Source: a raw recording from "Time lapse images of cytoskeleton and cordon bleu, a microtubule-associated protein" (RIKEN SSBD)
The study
The authors ask how microtubules affect condensate formation and actin assembly by the actin nucleator Cobl (cordon-bleu) at epithelial junctions, using live-cell imaging and assays with purified proteins.

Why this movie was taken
It is a photobleaching (FRAP) test of Cobl clusters at the apical membrane of a live Eph4 mouse mammary epithelial cell transiently expressing EGFP-tagged full-length mouse Cobl (grey). A companion recording does the same at a cell-cell junction. Single-channel laser-scanning confocal; no microtubule, actin or junction marker is shown. 65 frames, set interval 5 s, 0 to about 329 s. Frames 1 and 2 are pre-bleach; between frames 2 and 3 a 3 µm square (about 148 pixels wide), centred about 64% across and 42% down, was bleached at 488 nm. The bleach step probably added about 9 s (inferred; no per-frame times). Field 11.4 x 8.4 µm, enlarged 5x from 0.101 µm acquired pixels to 0.0203 µm per pixel, so fine detail is limited. Fixed linear contrast; no drift correction, so clusters may shift relative to the bleached square.

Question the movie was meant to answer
After bleaching, does EGFP-Cobl signal in the apical clusters change, how much and how fast, compared with clusters outside the square?

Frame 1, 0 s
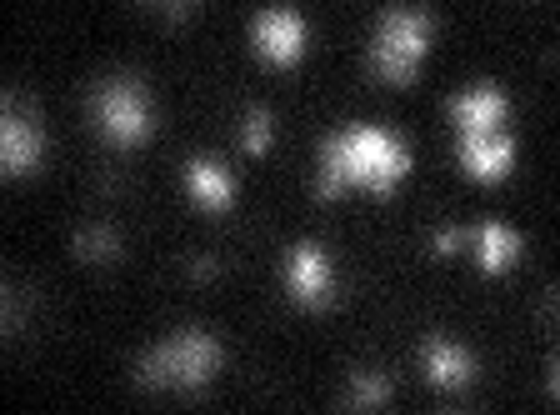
Cobl is an actin nucleator that needs all three of its actin-monomer-binding WH2 domains to start new filaments (PMC4559358). In this mouse mammary epithelial cell, EGFP-tagged full-length Cobl gathers into separate clusters at the apical membrane. In mouse enterocytes Cobl is enriched in the terminal web, where it helps form filaments beneath the brush border; losing it does not reduce microvillus density (PMC7341751). The study asks how microtubules affect Cobl condensates, but neither actin nor microtubules are labelled here, so the signal reports only where Cobl is concentrated.

Before bleaching, Cobl is strongly partitioned: roughly a dozen and a half clusters, mostly about 1 µm across, stand out from a dim surrounding pool. They differ in brightness, through Cobl content or depth relative to the focal plane. The largest, nearly 2 µm wide to its faint edge, is lobed and unevenly bright, and a neighbour is a touching pair; these could be merging or splitting clusters, or simply packed subunits, which one frame cannot settle.

The bleach will cover this large cluster and leave most others as references. Returning fluorescence would mean that unbleached Cobl enters from the surrounding pool or other clusters; little return would suggest tightly held Cobl or too little exchangeable Cobl nearby. Because the protein is overexpressed, cluster size and abundance may exceed the endogenous state.

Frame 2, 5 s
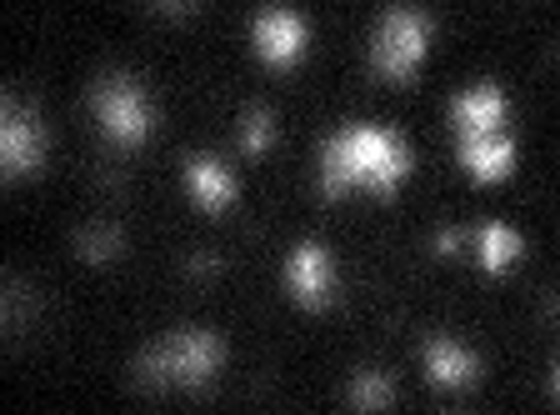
The Cobl clusters hold steady over these 5 s before the bleach. Each keeps its position, approximate size and relative brightness, and the touching pair beside the large cluster neither fuses nor separates. The slightly different graininess inside the large cluster is no greater than the frame-to-frame noise in its neighbours, so it is not evidence of Cobl rearranging internally.

This stability means that the amount of Cobl in each cluster is roughly constant on this timescale, but it does not show that the molecules are fixed. A cluster whose Cobl is tightly bound, perhaps to actin or the apical cortex, would look the same as one in which Cobl enters and leaves at equal rates. Bleaching separates these possibilities by marking the resident molecules dark. With so little drift or dimming here, a sudden loss confined to the large cluster in the next frame could be attributed to the bleach.

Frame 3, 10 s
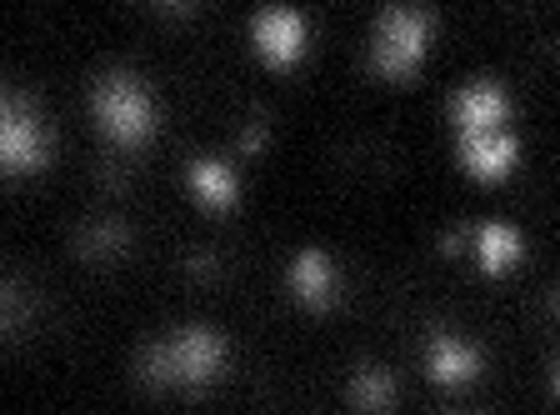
The bleach has marked the Cobl in the large cluster dark: only a trace, a few per cent of its former signal, remains at its position. The dim Cobl pool inside the square is bleached too and is now darker than the pool outside, so fluorescent Cobl must come from beyond the square. The Cobl molecules are probably still there with their EGFP destroyed, since the near-total loss is confined to the square and the touching pair and most other clusters keep their shape and position. Dispersal or movement of the cluster is therefore unlikely.

Little unbleached Cobl has entered by this first post-bleach image, which argues against replacement of most of the cluster within moments, but the delay after the bleach is uncertain and slower exchange remains open.

Neighbours also lose signal, and the loss falls with distance: about two-thirds in the small satellite beside the square and half in the cluster just below it, about a fifth to a quarter in the touching pair and others roughly 1 µm away, and little or none at the far left edge. This gradient fits stray bleaching light, perhaps with some exchange with the bleached pool, better than a focus shift. These nearby clusters are therefore not fully unbleached references.

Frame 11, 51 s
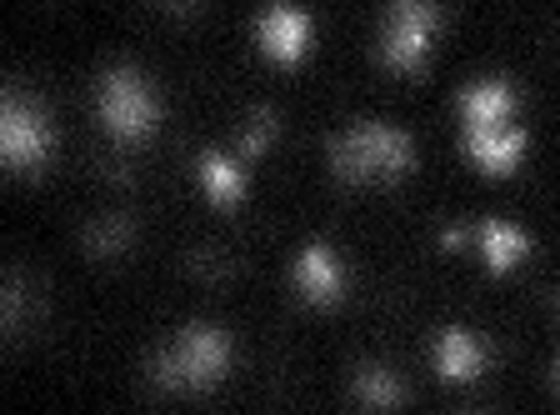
The large cluster is exchanging its Cobl: unbleached EGFP-Cobl enters it over these 41 s, presumably as dark molecules leave. Signal is faint at 15 s, clear by about 30 s (roughly a quarter of the pre-bleach level) and still rising at 51 s, when it reaches about 40%. So at least part of its Cobl is mobile, turning over in tens of seconds. The return of the same broad outline in the same place, relative to slightly drifting neighbours, supports refilling of a persistent scaffold or condensate rather than assembly of a new cluster.

The signal returns across the whole cluster, core and edge nearly in step, with no bright rim advancing inward. Either entry or binding is slower than mixing inside, or Cobl binds throughout a porous interior, as modelled for networked condensates (PMC13645380); supply from above or below the focal plane could look similar. The touching pair shows little loss over this period, so the dim surrounding pool is the likelier immediate source. The cluster just below and the small satellite, both partly bleached, also brighten. The satellite refills as a longer, more diffuse patch that reaches closer to its compact neighbour than before.

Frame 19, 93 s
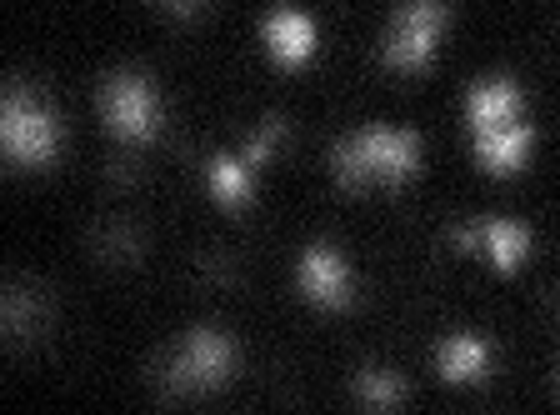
The large cluster keeps taking in unbleached EGFP-Cobl, but more slowly: its signal rises from about 40% to just over half of its pre-bleach level over these 42 s and stays below the touching pair. Slowing is expected as fluorescent and dark molecules approach exchange balance. A tightly held Cobl fraction, or a fluorescent pool depleted by the bleach, could also limit recovery, so a plateau cannot be called yet.

The refilling cluster is somewhat brighter on the side toward the touching pair, as it was before the bleach, and both sides have recovered a similar fraction of their own earlier signal. Incoming Cobl is therefore restoring the cluster's original uneven density or thickness, and gives no sign of entering from one side.

Clusters outside the square mostly keep their form while shifting slightly together, which suggests movement of the cell or stage. The partly bleached satellite, already stretched out, lies still nearer its compact neighbour, and the dark gap between them becomes shallower. That could be early coalescence, Cobl redistribution or a change in depth; fusion is not shown.

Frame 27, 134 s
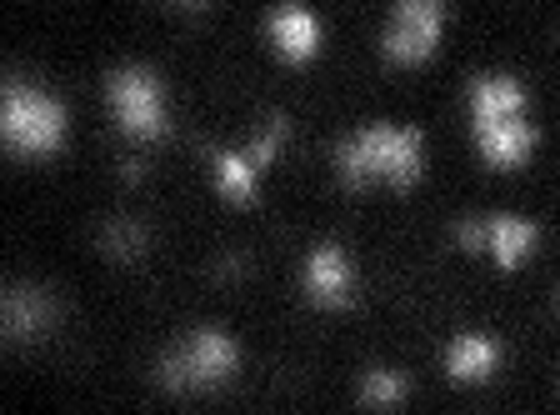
The large cluster still gains EGFP-Cobl, now slowly: its signal rises from just over half to about 60% of the pre-bleach level over these 41 s, against about 40 points in the first 40 s after the bleach, and it remains below the touching pair. Unbleached clusters brighten slightly as well, so part of the rise may be focus. The remaining shortfall could be tightly held Cobl, a slowly exchanging fraction or a fluorescent pool reduced by the bleach.

As it refills, the cluster regains an uneven, lobed outline with a notch on its lower side. Incoming Cobl probably occupies an existing organization of subunits, rather than a uniform, rounded drop.

The satellite remains a thin arm angled toward its compact neighbour and does not merge or round up, which weakens the idea of early coalescence. The touching pair also stays two-lobed. Below it, by contrast, a small companion spot that was separate before the bleach now forms a shoulder on its brighter neighbour.

Molecules can thus exchange while most cluster shapes persist, as expected of a viscous condensate or one tethered to the cortex, perhaps through actin. Clusters at the far left, and the dim pool itself, begin to brighten, which suggests a changing depth of the apical membrane.

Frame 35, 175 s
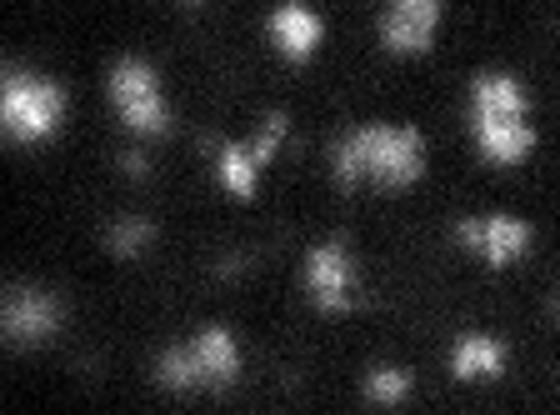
The large cluster's EGFP-Cobl is creeping upward: over these 41 s it gains about four points of its pre-bleach level, reaching roughly 64%, and the rise is steady though small. Bright reference clusters gain a little as well, so perhaps half reflects focus. The cluster keeps its notched, lobed outline below the intensity of the touching pair. Net entry of fluorescent Cobl is now slow, as a slowly exchanging fraction would produce.

Clusters farthest from the bleached square, on the left, brighten much more, and the faint ones there become more compact; small clusters along the lower edge and the dim pool brighten too. They were not targeted, and so many changing together makes a slight tilt or rise of the apical membrane into focus more likely than Cobl recruitment. These clusters are therefore poor references for judging how complete recovery is.

The satellite is still a thin arm and the touching pair stays elongated, neither rounding up. This persistence strengthens the case for slow relaxation or tethering, though it cannot distinguish them.

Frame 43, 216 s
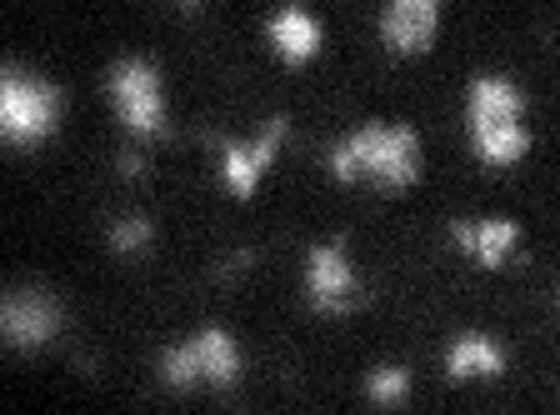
The large cluster continues its slow gain of EGFP-Cobl, from about 64% to nearly 70% of its pre-bleach level over these 41 s, and remains below the touching pair. The gain is uneven. The lobe facing away from the pair, previously dimmer and diffuse, brightens about three times as much as the rest and becomes more compact and distinct from about 190 s, which sharpens the notch beneath it. Cobl is probably still refilling or concentrating locally there, but a small change in depth could do the same, especially as other unbleached clusters have also been brightening, so this is not secure evidence of a separate recovery phase.

The cluster below the touching pair also changes shape gradually, from a broad patch to a more angular, notched form. It was not the bleach target, so Cobl clusters can remodel without being targeted, perhaps as underlying cortex shifts or subunits move. The broad cluster at the lower left likewise resolves into two lobes. The satellite arm now meets its neighbour at the base, but they keep a V shape instead of rounding up, so contact has not produced visible liquid-like fusion.

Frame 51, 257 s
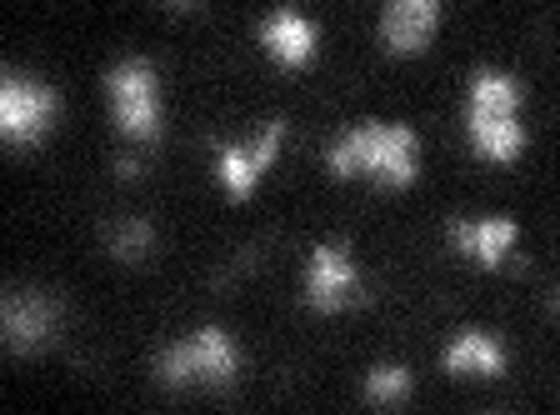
The large cluster's EGFP-Cobl changes little over these 41 s: a gain of about three points, to roughly 72% of its pre-bleach level, is barely larger than the scatter between frames, and its brightest part is still slightly below that of the touching pair. The lobe that sharpened earlier persists and the notch stays open, so that remodelling was lasting, though its cause (local Cobl gain or depth) remains unresolved.

On the far left, the faint clusters brighten until about 230 s, then dim and blur, partly undoing their earlier brightening, and a faint patch nearer the centre thins into a diffuse streak. The bright clusters near the bleached one do not fade comparably. The reversal favours changing depth of the apical membrane over sustained Cobl recruitment, but real Cobl loss from small clusters is possible.

The V-shaped cluster keeps its arm, and the pair keeps two lobes. Contact for about a minute without rounding fits tethered or slowly relaxing Cobl assemblies whose molecules nevertheless exchange.

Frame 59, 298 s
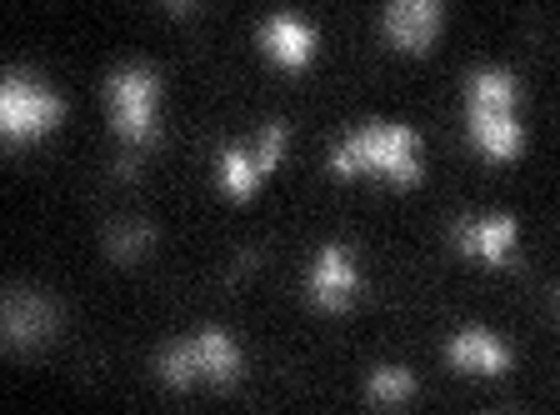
The large cluster still gains EGFP-Cobl slowly, from about 72% to 75% of its pre-bleach level over these 41 s, and its lobes and notch persist. Several bright neighbours, including the touching pair, dim by a few per cent, so focus is not simply improving for all clusters. The brightest part of the large cluster now matches that of the pair, although it was brighter before the bleach. Nearly 290 s after the bleach, Cobl molecules have turned over substantially, yet the cluster has not relaxed into a smooth, round drop.

The satellite arm keeps its length and its contact with its neighbour near the base. A shallow gap between them shows in some frames and is faint or absent in others, so their contact is neither advancing toward fusion nor clearly breaking; tethers to the cortex could hold them apart.

The faint clusters on the lower left dim further, while the brightest cluster above them holds. Uniform imaging bleaching would not do this. Local sinking of the membrane out of focus remains likely, but the selectivity leaves room for real Cobl loss from these small assemblies.

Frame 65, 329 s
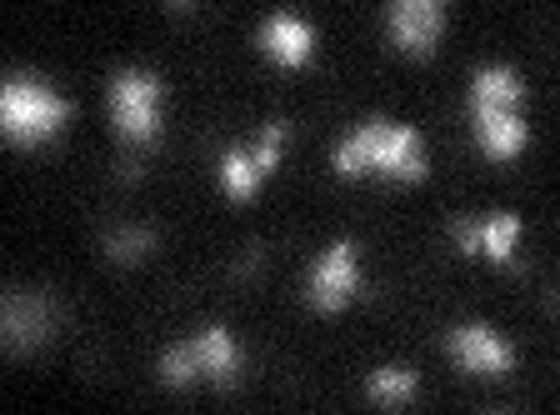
The large cluster ends the recording still gaining EGFP-Cobl slowly, by about three to four points over these 31 s, to nearly 80% of its pre-bleach level. No plateau has been reached. Its brightest part equals or slightly exceeds that of the touching pair, and its broad, lobed form persists although the notch is shallow. Some of its Cobl therefore exchanges within tens of seconds and more over minutes, while the assembly lasts more than five minutes. A fast, partial return followed by a slow one is what a model predicts when some molecules are mobile and the rest bind and leave a network (PMC13645380); slow refilling of the depleted pool is another possible cause. The missing fifth could be slowly exchanging Cobl or bleached Cobl still circulating, and one bleached cluster cannot separate these.

The cluster below the touching pair still consists of a bright, compact part and a dimmer part facing the large cluster. The dim part descends from the small companion spot that was separate at the start, so the division probably reflects two assemblies that drew together and never merged, rather than one beginning to split.

The satellite still touches its neighbour without merging, and the shallow gap between them fluctuates between frames. Slow relaxation or cortical tethering remains plausible, but a role for actin or microtubules is untested here.

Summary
Cobl, an actin nucleator, concentrates in separate clusters at the apical membrane of this mammary epithelial cell, above a dim surrounding pool. The clusters were stable over the 5 s before the bleach. By 10 s the bleach had darkened the large cluster and the pool within the square, and had partly dimmed neighbours, most strongly those nearest the square. Unbleached EGFP-Cobl then entered, faintly at 15 s, clearly by 30 s and across the whole cluster by 51 s. Entry slowed afterwards but did not stop: the signal rose from about 60% of its pre-bleach level at 134 s to nearly 80% at 329 s, part of which may be focus. The cluster regained its lobed, notched outline. Elsewhere, a partly bleached satellite refilled as an arm, touched its neighbour by about 190 s and formed a V without merging, and the touching pair stayed two-lobed. Thus Cobl molecules exchange within tens of seconds to minutes while the assemblies persist.

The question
Largely answered for this one cluster. Its signal falls to a few per cent at 10 s, then returns to about 40% of its original level by 51 s, 60% by 134 s, 69% by 216 s and 78% by 329 s; dividing by bright reference clusters gives almost the same final value. One exponential describes this poorly; two do better, with a fast part of about 25 s (nearly two-fifths of the original signal) and a slow part of a few minutes. Frames at 0, 10, 51, 134 and 329 s show this best. The touching pair and similar clusters about 1 µm outside the square lose only about a fifth to a quarter at the bleach, and far clusters little, so the large loss and return are due to the bleach and subsequent exchange. The exact rates remain uncertain: there is one bleached cluster, the bleach delay is inferred, and focus changes affect the references. Recovery has no plateau, so an immobile fraction cannot be assigned. In the companion recording, bleached Cobl at a junction also regains about half its signal in the first 40 to 50 s. The movie does not test microtubule dependence.

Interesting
First, the notch on the large cluster's lower side, visible before the bleach, returns as new Cobl enters, and both sides of the cluster refill in step. A lasting scaffold may set its shape while Cobl exchanges. Confidence is moderate; repeat the bleach with an actin marker, then with actin depolymerized, and ask whether the outline still returns.

Second, the satellite and its neighbour stay in apparent contact for over 100 s without rounding up. Cortical tethering or high viscosity could prevent fusion. I am fairly sure of the non-fusion, but unsure of true contact; fast volumetric super-resolution imaging, with and without actin or microtubule disruption, would test it.

Third, untargeted clusters change substructure: the broad lower-left cluster resolves into two lobes by about 216 s, and a small companion below the touching pair, separate at first, becomes a broader patch against its neighbour by about 134 s. Clusters may be groups of smaller Cobl units that rearrange. Confidence is low because depth changes could mimic this; z-stacks with a membrane marker, using endogenously tagged Cobl, would separate the two.

